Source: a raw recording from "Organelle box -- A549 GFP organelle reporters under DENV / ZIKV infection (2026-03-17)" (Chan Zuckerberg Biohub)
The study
Live A549 human lung adenocarcinoma cells, each well carrying one GFP-tagged organelle marker, were imaged in 3D every 6 hours on a spinning-disk confocal, uninfected or infected with dengue or Zika virus.

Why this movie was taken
It is one field of many in a systematic collection, not chosen for what it shows. Well C2, dengue virus infection. Left panel: GFP-tagged H2BC21, a marker for chromatin, as a maximum projection that may not span the cells' whole depth, reduced in size, gamma 0.7, fixed contrast; the brightest parts can saturate. Right panel: label-free phase of the same field, one plane, reconstructed from brightfield. 0.353 µm per pixel. Five frames, at 0, 6, 12, 18 and 24 h after the first frame; filming began a few hours after virus was added, exact delay and dose not given. No channel reports which cells are infected. Cells can move, divide or detach unseen between frames. No correction for bleaching, drift or focus. Fields of one well may overlap and are not independent replicates. Zika-infected (well D2) and uninfected (well A2) fields with this marker are companion movies.

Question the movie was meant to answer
Do the chromatin marker, nuclear shape, cell number or cell appearance change over 24 h in a dengue-exposed well, and if so how and when?

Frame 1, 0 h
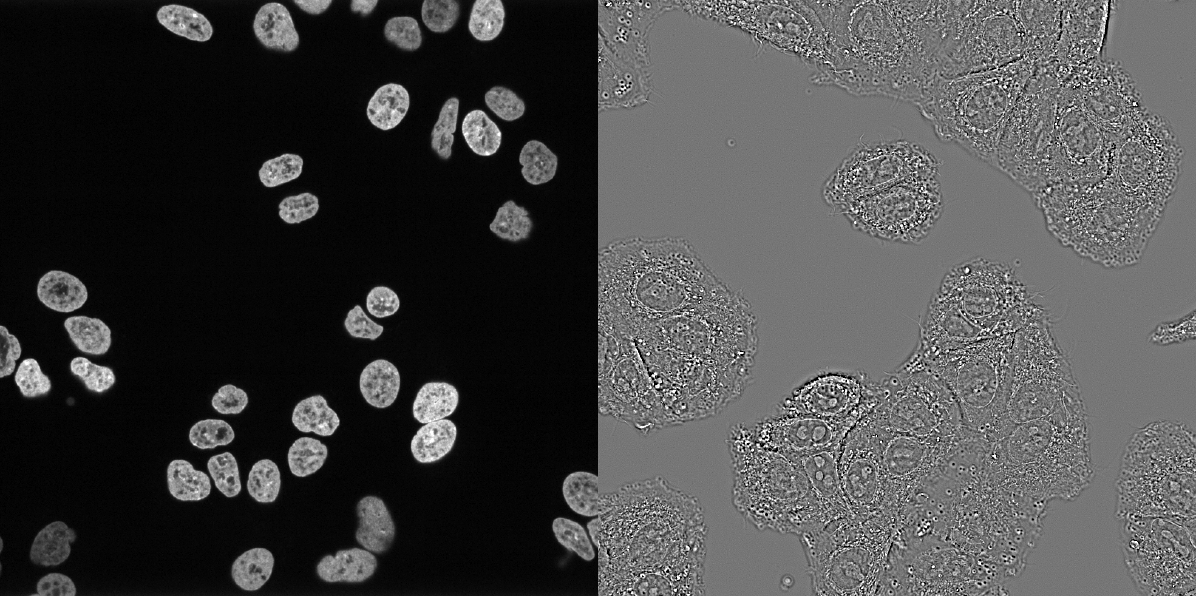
These A549 cells, an epithelial lung cancer line, grow as cohesive islands with cell-free ground between them. GFP-tagged H2BC21 is a histone H2B, part of the protein core that DNA wraps around, so it maps where chromatin lies and how densely it packs. Nucleoli, where ribosomes are assembled, exclude most chromatin and appear as dark holes.

Dengue is an RNA virus that replicates on ER membranes in the cytoplasm, so any effect on chromatin would probably be indirect, through stress, cell-cycle changes or death. In other work, though, some dengue capsid protein enters nuclei and binds histones. The movie asks whether such effects emerge over 24 h.

At this first time point, a few hours after virus was added, the population looks like healthy interphase cells. Nuclei are mostly smooth ovals, some indented or lobed, with fine chromatin texture, small dense foci and clear nucleolar gaps. I see no condensed mitotic chromosomes or fragmented nuclei. The cells are flat, spread and granular, and a two-cell island may be daughters of one division. Nuclei differ in brightness, probably through reporter expression, DNA content or height relative to the projected planes. Nothing here identifies infected cells; this is an early baseline, not a pre-infection one.

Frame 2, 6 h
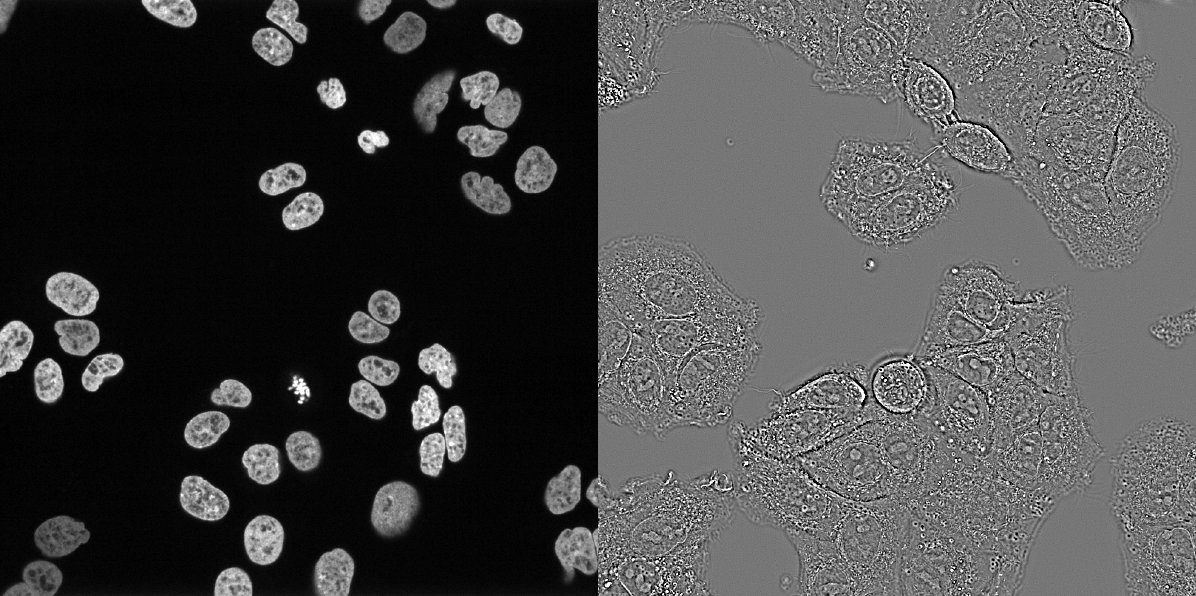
Cells are dividing in this population. In the central island, one cell has rounded up and its chromatin has condensed into short, very bright pieces not aligned on a plate. This is probably prometaphase, when the nuclear envelope is gone and spindle microtubules are capturing chromosomes. The smooth, intact cell outline argues against apoptotic fragmentation.

At the edge of the upper island, two compact cells with small, dense, lobed nuclei, a little over half the typical nuclear area, stay joined by a thin bridge. They are probably new daughters finishing cytokinesis, with chromatin still decondensing.

Elsewhere in the central island, four similarly bright, partly irregular nuclei stand where two stood at 0 h, and two stand where one large nucleus stood, most simply through unseen divisions. The two-cell island still has two nuclei; one is about a quarter larger and the other almost unchanged, so growth through interphase fits but is uneven.

Most other nuclei keep clear nucleolar gaps and fine texture. So dengue exposure has not blocked division here, though the dividing cells may be uninfected.

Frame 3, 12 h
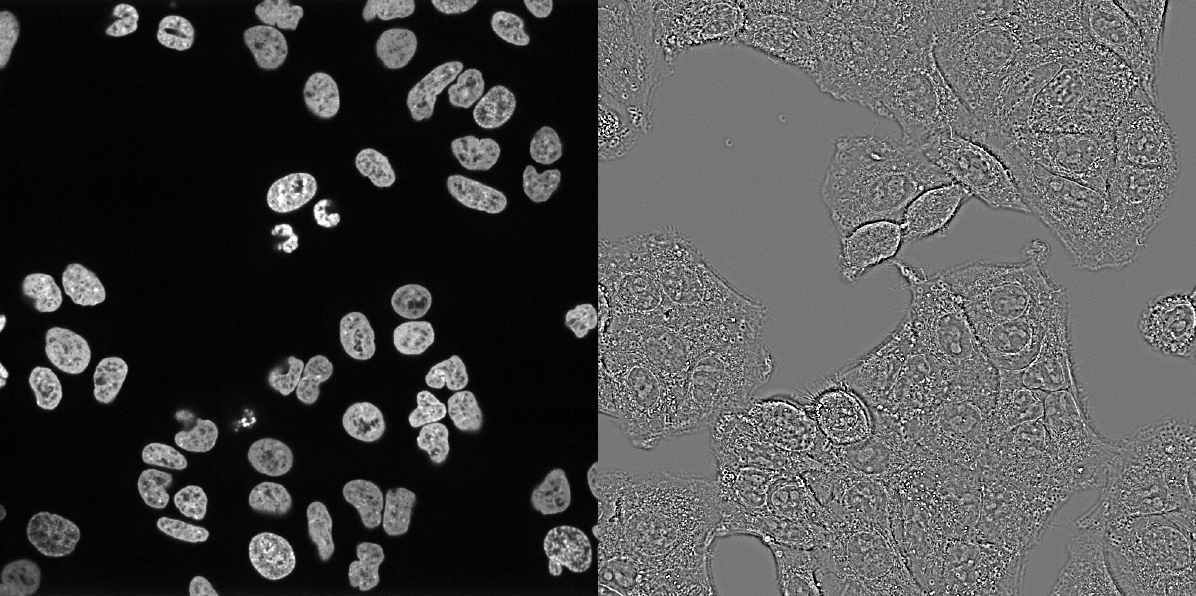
The population keeps dividing. In the two-cell island, one cell has split: two compact, spindle-shaped cells now carry small, very dense, C-shaped nuclei typical of chromatin just starting to decondense after mitosis, while the other cell keeps one large nucleus with nearly twice the field's typical H2B signal, as expected after DNA replication. The bridged pair at the upper island now has larger, smooth oval nuclei, supporting the earlier reading of new daughters. Along that island's free edge, another pair of thick, touching cells with dense nuclei, one C-shaped, are probably also recent daughters.

Two large nuclei, one in the dim lower island and one across the gap beside the central island, hold coarse, granular chromatin with blurred nucleolar gaps, probably early prophase condensation.

The central island gains roughly six nuclei, from about 18 to 24. Two equally dim nuclei lie near the site of one large dim nucleus, probably its daughters.

The outcome of the prometaphase cell is uncertain. A lobed pair near its old position could be its daughters. Alternatively, it is the rounded cell nearby, whose chromatin is now sparse bright fragments: delayed mitosis, early death, or chromosomes only partly captured in a tall cell.

Most nuclei retain nucleolar gaps and fine texture, so no population-wide dengue effect on chromatin is evident.

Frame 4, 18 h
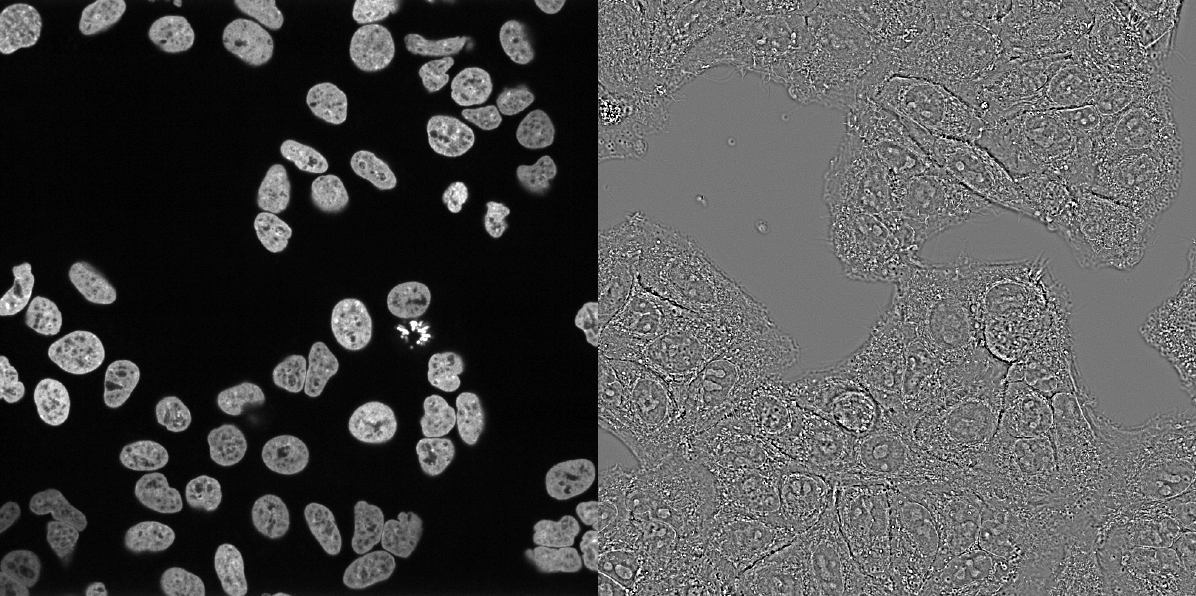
The population keeps dividing and is closing its gaps. In the former two-cell island, the large nucleus has given way to two ovals, each with a little over half its H2B signal, so it probably divided. The two dense C-shaped nuclei have expanded and regained nucleolar gaps as their cells flattened, as expected of mitotic exit. The two coarse, granular nuclei have each been replaced by two closely apposed nuclei with fine chromatin, supporting the prophase reading; the pair in the lower island is as dim as its probable mother.

At the upper island's edge, two small, bright, irregular nuclei replace one elongated nucleus and are probably new daughters. Nuclei in this crowded island are now more numerous and smaller, their median area falling from about 165 to 105 µm². In the central island, a nucleus has condensed into a bright ring of radiating chromosome arms inside a rounded cell, suggesting prometaphase viewed along the spindle axis.

The earlier bright fragments are gone. Extra interphase nuclei nearby would fit completed division, but a rounded cell remains there with only faint, blurred chromatin beside an indented nucleus, so death or a cell lying outside the projected planes is still possible.

Islands now merge as cells spread and multiply. I see no widespread condensation, fragmentation or cell loss attributable to dengue; infection status remains unknown.

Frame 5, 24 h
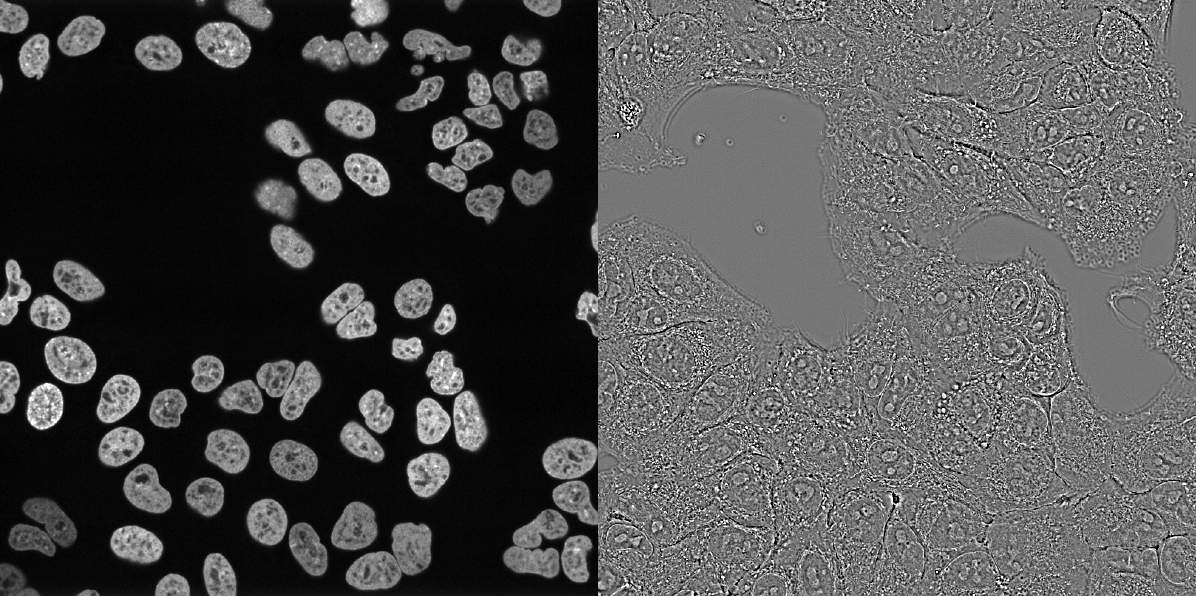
The population keeps dividing, and visible nuclei rise from about 65 to about 80. The condensed prometaphase chromosomes are gone, and two small, bright interphase nuclei flank their former site, most simply the daughters. Two large nuclei in the central island have each given way to a close pair of smaller ones whose combined H2B signal is slightly above the original's, so these probably divided unseen. At the upper island, the two bright new nuclei appear to have enlarged, as expected when chromatin decondenses after mitosis. In the island on the other side of the central one, one bright nucleus has become finely granular with little nucleolar gap and holds about twice the typical H2B signal, so it is probably approaching mitosis.

The rounded cell with faint chromatin is no longer evident, and one extra interphase nucleus lies nearby without debris. This suggests that the cell survived and flattened, though detachment remains possible.

Nuclei in the crowded upper island remain small, with a median near 120 µm² against 160 elsewhere, and look more lobed, probably from recent division and packing. A tiny dim body there could be a micronucleus or chromatin fragment.

Most nuclei keep nucleolar gaps and fine texture. Over 24 h this field therefore shows growth and no clear dengue effect, and infected cells remain unidentified.

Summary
GFP-tagged H2B marks where chromatin is and how tightly it packs, so it follows each nucleus through the cell cycle. At 0 h the A549 islands hold interphase nuclei with clear nucleolar gaps. At 6 h one rounded cell holds condensed, unaligned chromosomes, probably prometaphase, and two compact cells remain joined by a bridge, probably finishing cytokinesis. At 12 h another pair carries dense C-shaped chromatin, and two large nuclei have turned coarsely granular, probably in prophase. By 18 h the C-shaped nuclei have swollen and regained nucleolar gaps, the expected course of mitotic exit, and each granular nucleus has been replaced by two. A second cell is then in prometaphase, and by 24 h two small nuclei flank its former site.

Visible nuclei rise from about 40 to about 80, roughly one doubling, though cells crossing the field edge make this approximate. The cells also spread: cell-free ground shrinks from roughly a third of the field to about an eighth, the two-cell island touches its neighbours by 12 h, and a gap below the central island closes by 18 h. Division plus spreading is building a continuous sheet.

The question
Partly. Cell number roughly doubles across the five frames. Strong chromatin condensation is confined to a few cells per frame, and most of it resolves into new interphase nuclei, so it looks mitotic. Most nuclei keep their texture and nucleolar gaps; those in the crowded upper island become smaller by 18 h and more lobed by 24 h. Cells stay flat and granular, and I see no widespread rounding, fragmentation or loss. Companion fields agree: nuclear counts rise about 1.8 to 2.1-fold in three dengue fields, this one included, and about 1.9 and 2.3-fold in two uninfected ones, and chromatin contrast is similar, so no slowing of growth stands out. A few shrunken, blistered, probably dying cells appear in the other two dengue fields, one from the first frame, so infection need not be the cause. The field therefore shows no clear dengue effect. It cannot show that infection has none: infected cells are unidentified, few may be infected, effects may come later, and a few fields from one well per condition could hide a modest change. In other work, A549 cultures that were entirely infected still looked like mock-infected ones at 28 h [PMC3966871], so normal appearance does not mean uninfected.

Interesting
1. One cell may have a prolonged or faulty mitosis. A rounded cell holds sparse bright chromatin fragments at 12 h, and a rounded cell nearby has only faint chromatin at 18 h. By 24 h interphase nuclei stand there without debris. An uninfected field also shows a rounded cell with only faint, blurred chromatin, so a tall cell outside the projected planes is a simpler reading. Confidence is low, because identity is uncertain across 6 h gaps. Full-depth imaging every 5 minutes, followed by viral antigen staining, would test it.

2. Nuclei in the upper island become small and lobed, with a tiny dim body nearby at 24 h. Crowding and recent division probably explain the shapes; the body could be a micronucleus. Lobed nuclei and similar small bodies also occur in an uninfected field, so neither points to dengue. I am fairly sure of the shapes, not of the cause. Compare nuclear volume with local density, and stain lamin, DNA and centromeres.

3. Reporter brightness may be inherited. A dim group at the lower island stays dim throughout; its granular nucleus at 12 h gives way to two dim ones at 18 h, and another large dim nucleus gives way to two dim ones at 12 h. Confidence is moderate, since height or DNA content could contribute. Lineage tracking with full-depth GFP and DNA measurements would distinguish these.

